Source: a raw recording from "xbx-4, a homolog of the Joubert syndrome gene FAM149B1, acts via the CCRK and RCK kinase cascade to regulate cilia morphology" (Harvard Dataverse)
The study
XBX-4 is the worm homolog of the Joubert syndrome protein FAM149B1. The authors filmed GFP-tagged XBX-4 in sensory cilia of live wild-type worms and dyf-18 mutants (DYF-18 is the worm CCRK kinase), in AWA, amphid and phasmid neurons, to make kymographs and measure particle velocities.

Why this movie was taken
It is one wild-type AWA recording of many. The deposit includes recordings used for kymographs and others filed as not moving or discarded, so movement should not be assumed. The field is the head of a live worm at the cilia of the AWA olfactory neuron. Grey is XBX-4::GFP, inferred to be driven by a gpa-4-derived AWA promoter; dendrites and autofluorescence may also appear. Single plane, one channel (488 nm), 22 frames 0.302 s apart (0 to 6.3 s), each the mean of 3 raw frames; 512 x 512 px, 0.133 µm per pixel. No stimulus is recorded; age, immobilisation and orientation are unknown. Smoothed, fixed contrast, gamma 0.5; bright spots may clip, bleaching is uncorrected. The stack was probably motion-aligned, so shifting black edges or whole-image jumps can be artefacts.

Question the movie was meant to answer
Does XBX-4::GFP signal move along the AWA cilia in a wild-type worm, and if so, in which direction and how fast?

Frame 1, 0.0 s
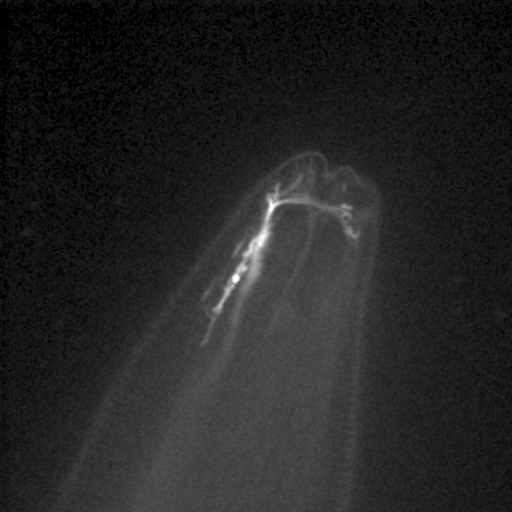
The AWA olfactory neuron is one of a left-right pair. Its dendrite runs forward to the nose and ends in a branched cilium that the amphid sheath glia surrounds, where receptors for attractive odours such as diacetyl work. In other worm cilia, kinesin-II and OSM-3 carry intraflagellar transport (IFT) cargo toward the tip and dynein-2 returns it, at roughly 0.5 to 1.3 µm/s. The recording asks whether XBX-4 travels along the axoneme this way or stays in place. At 1 µm/s, a particle would advance only about 0.3 µm per frame.

At the start, XBX-4::GFP fills much of one arbor just behind the lips. A blurred process, probably the dendrite below focus, joins a bright region that is a plausible ciliary base. From there the arbor reaches a fork near the lips, sends a branch about 10 µm across the nose to a hooked, finely branched end, and includes a beaded process running back about 15 µm. That uneven filling suggests XBX-4 is present along much of the cilium, with local concentrations. The brightest bead could be an IFT cargo, a stalled aggregate, a swelling or overlapping branches, and one frame cannot tell these apart or show direction. The polarity of the beaded process, with its tip probably pointing backward, also remains an inference.

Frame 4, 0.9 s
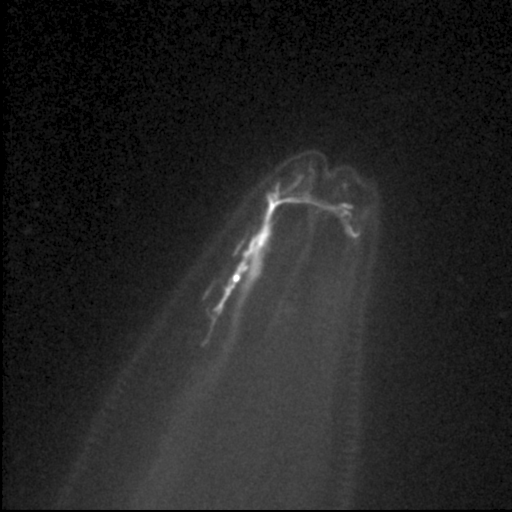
The brightest XBX-4 accumulation stays put: the large bead on the backward-running process keeps its distance from the fork to within a few hundredths of a micrometre over 0.9 s. A particle carried steadily at 1 µm/s would have advanced about 0.9 µm, so this bead is not a continuously moving IFT cargo over this interval. A stalled aggregate, a swelling or overlapping branches all still fit, as does a cargo that is pausing.

The smaller beads beside it, the branch across the nose and its hooked end also keep their arrangement, with no spot that can be followed from frame to frame. Faint particles could still be moving through the continuous signal along the axoneme without standing out, so this argues for a largely stationary visible pool, not for absence of transport. The arbor and the surrounding head tissue both dim by a few percent, so bleaching explains the fall better than XBX-4 leaving the cilium.

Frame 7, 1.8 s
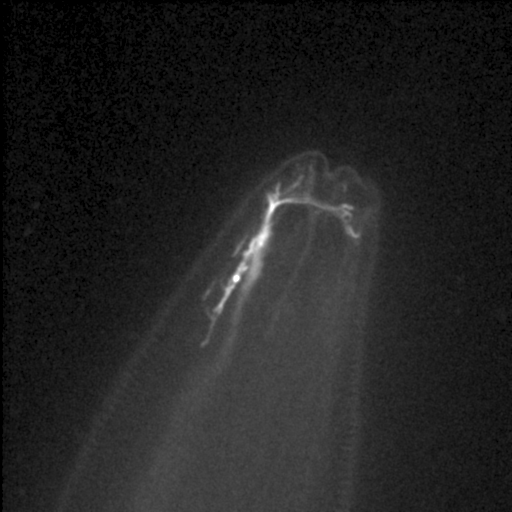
The bright XBX-4 pool still shows no net transport. The large bead has now held its place relative to the fork for 1.8 s, long enough for even a slow 0.5 µm/s IFT cargo to travel about 0.9 µm, a shift that would be easy to see. A brief pause is therefore becoming a less likely explanation, and XBX-4 held in an aggregate, or seen through a swelling or overlapping branches, fits better. The neighbouring beads and the fork also keep their spacing.

The stalk between the plausible ciliary base and the fork may be different. From about 1.2 s, faint brighter and dimmer patches in its continuous signal, only 2-4% from the local level, begin to shift toward the fork. They can be separated from the steady signal only by subtracting it, and half a second is too short to give a speed. If they persist, they would suggest that a small fraction of XBX-4 travels through a mostly fixed pool.

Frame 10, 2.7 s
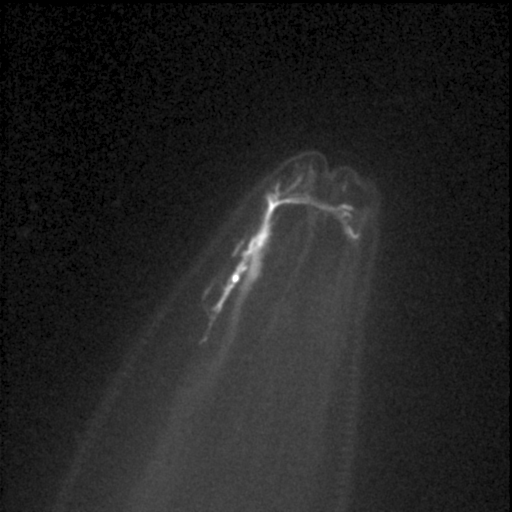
A small part of the XBX-4 now appears to move forward through the stalk while the bright pool stays fixed. A slightly brighter patch, followed by a dimmer gap, advances from the plausible base toward the fork at about 0.8-0.9 µm/s, a shift of nearly 0.8 µm since 1.8 s. The contrast is only 2-4% of the local signal, but the direction and speed fit anterograde IFT, which other work has seen in the AWA stalk with the IFT protein OSM-6 (PMC11593760). The brightest accumulation, in contrast, has kept its distance from the fork for 2.7 s, when even a 0.5 µm/s cargo would have gone about 1.35 µm. The branch across the nose and its hooked end also keep their arrangement.

The far end of the backward-running process lies roughly 0.2-0.3 µm closer to the fork and has swung outward by about 0.2 µm. Parts nearer the fork move less, so bending or tilting of the head behind the nose probably explains it. Ciliary shortening or return of XBX-4 toward the base is not needed.

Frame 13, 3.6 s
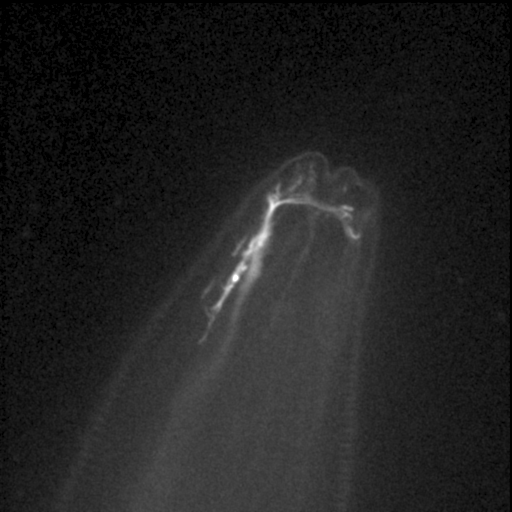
XBX-4 continues to divide into a large fixed pool and a faint moving fraction. In the stalk, the dim gap keeps advancing at about 0.85 µm/s and is close to the fork by 3.6 s, with a brighter patch behind it. Both halves of the stalk's width carry the same forward drift, and the tissue on either side does not, which favours transport along the cilium over head movement. The brightest accumulation has kept its distance from the fork for 3.6 s, during which even a 0.5 µm/s cargo would have moved about 1.8 µm. The neighbouring beads and the branch across the nose also hold their positions, so XBX-4 there is probably retained on or beside the axoneme or in swellings, though overlapping branches could also brighten such a site.

The far end of the backward-running process has swung outward by a further 0.2 µm, with almost no change in its distance from the fork. The nearby dendrite and the cuticle on the opposite side of the head shift the same way by about 0.1-0.3 µm. That shared sideways swing supports head bending over ciliary shortening or growth.

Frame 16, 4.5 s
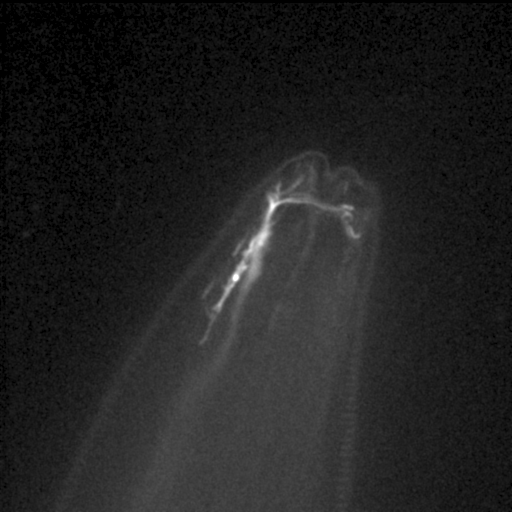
XBX-4 still drifts forward within the stalk, where a brighter patch follows the earlier gap and reaches the fork region by about 4.5 s. The passage of alternating richer and poorer stretches is what irregularly loaded IFT trains would produce. No matching backward movement stands out, although returning cargo could be dimmer or more evenly spread. Beyond the fork and along the backward-running process the signal stays fixed: the brightest accumulation has not left its place after 4.5 s, when a steady 0.5 µm/s cargo would have gone about 2.25 µm. The far end of that process has moved only about 0.1 µm back inward, so there is no sign of the cilium lengthening or shortening.

A fixed site need not hold the same molecules throughout. XBX-4 could bind and leave at equal rates, or diffuse through the cilium, without shifting the pattern, and only photobleaching or single-molecule tracking would separate this from stable retention. The side filaments fade only as much as the rest of the head, so nothing suggests XBX-4 leaving those branches.

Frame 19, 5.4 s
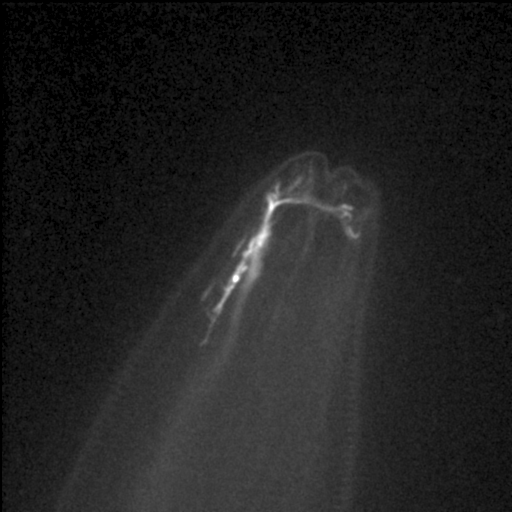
The bright XBX-4 pool stays fixed in the AWA cilium. The brightest accumulation has stayed at its starting distance from the fork for 5.4 s, while a steady 0.5 µm/s IFT cargo would have covered about 2.7 µm, and the branch across the nose with its hooked end keeps its shape. In the stalk, a fainter dim stretch still shifts toward the fork at about 0.8 µm/s, weaker than the earlier patches and closer to the noise.

The tip of the backward-running process swings back inward by about 0.25 µm, together with the dendrite and the cuticle across the head, undoing the earlier outward swing. The whole head behind the nose is probably bending gently, without XBX-4 moving between branches.

A regulatory protein could use both modes, riding IFT trains in part and acting locally where it is retained. Other work places XBX-4 upstream of the kinase DYF-18 (PMC9391949), so a retained pool could act there with it, but that is a guess this movie cannot test.

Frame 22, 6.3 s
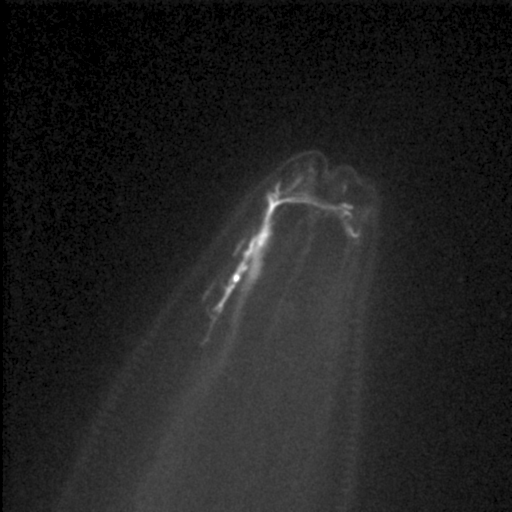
XBX-4::GFP ends the recording mostly where it began, with the brightest accumulation still at its starting distance from the fork after 6.3 s, when a steady 0.5 µm/s IFT cargo would have travelled about 3.2 µm. The neighbouring beads and the branch across the nose also hold their places, and the tip of the backward-running process is back close to its starting position. The cilium and the head tissue have dimmed together by roughly 15-17% since the start, so bleaching, not loss of XBX-4, probably explains the fading.

Within this fixed pool, the stalk is the exception. Over the whole recording, intensity changes reach successive points along it with a growing delay, giving a speed of about 0.8-0.95 µm/s from the plausible base toward the fork. This is probably anterograde IFT of a small fraction of XBX-4. Neither movement toward the base nor transport in the outer branches was resolved. Retention on or beside the axoneme, or in local swellings, fits the bright sites best, with overlapping branches still possible. One short recording cannot show how XBX-4 behaves in other AWA cilia or other neurons.

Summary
AWA detects attractive odours with a tree-like cilium whose branches spread dorsally and ventrally within the amphid sheath glia (PMC3965213). In other worm cilia, kinesin-II and OSM-3 carry cargo along the axoneme toward the tips and dynein-2 returns it. Here, XBX-4::GFP fills much of one arbor at 0.0 s, from a plausible ciliary base to a fork near the lips, a roughly 10 µm branch across the nose, and a beaded process running backward. From 0.0 to 6.3 s nearly all of this pattern stays fixed. The brightest accumulation keeps its distance from the fork to within a few hundredths of a micrometre, although a steady 0.5 µm/s cargo would have travelled about 3.2 µm. In the stalk between base and fork, however, faint richer and poorer patches, 2-4% from the local signal, move toward the fork at about 0.8-0.95 µm/s, most clearly from about 1 to 4.5 s. The backward tip swings outward until about 3.6 s and back by 5.4 s, together with the dendrite and opposite cuticle, so the head bends slightly. Cilium and head tissue dim together by about 15-17%, probably from bleaching. XBX-4 therefore looks mostly retained, with a small fraction probably carried by anterograde IFT.

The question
The movie answers partly. XBX-4::GFP probably does move in this AWA cilium, from base toward fork along about 4 µm of stalk, at roughly 0.9 µm/s. The stretch from 1.2 to 4.5 s shows it best, after the steady signal is subtracted; it is too faint to follow by eye. The same drift appears in each half of the stalk's width, without motion alignment, and not in the tissue beside it. Confidence is moderate, because the patches are weak, several branches were tested and the base is inferred. No return movement was resolved. In the branch across the nose and the beaded process nothing was seen to move; a single steady particle about 15% brighter than its surroundings would have stood out there, but dimmer or rarer cargo would not. The bright accumulations clearly do not travel. One worm cannot represent all wild-type AWA cilia.

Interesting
1. XBX-4 is concentrated in beads along the backward-running process, one far brighter than the rest. These could be retention sites, overexpression aggregates or membrane swellings. Their stability is clear, but their nature is not. Endogenously tagged XBX-4 with membrane and tubulin markers would separate these, and FRAP would test exchange.

2. Moving and fixed XBX-4 share one cilium, with movement found only in the stalk. Some AWA branches lack discernible microtubules (PMC3965213), so cargo might leave IFT trains beyond the fork, or the outer signal may simply be too weak to show it. Thin beaded backward filaments also appear in two other wild-type recordings, so they are not peculiar to this worm; whether they are ciliary branches or arise from the base is uncertain. Two-colour imaging of XBX-4 with OSM-6 and an AWA membrane marker would test both points.

3. A faint process lies behind the mid-nose, apart from the bright arbor. It might be the other AWA, another cell expressing the promoter, or autofluorescence, and its identity is uncertain. Its frame-to-frame changes are no larger than the noise. A z-stack with an AWA-specific second marker, plus non-transgenic controls, would identify it.

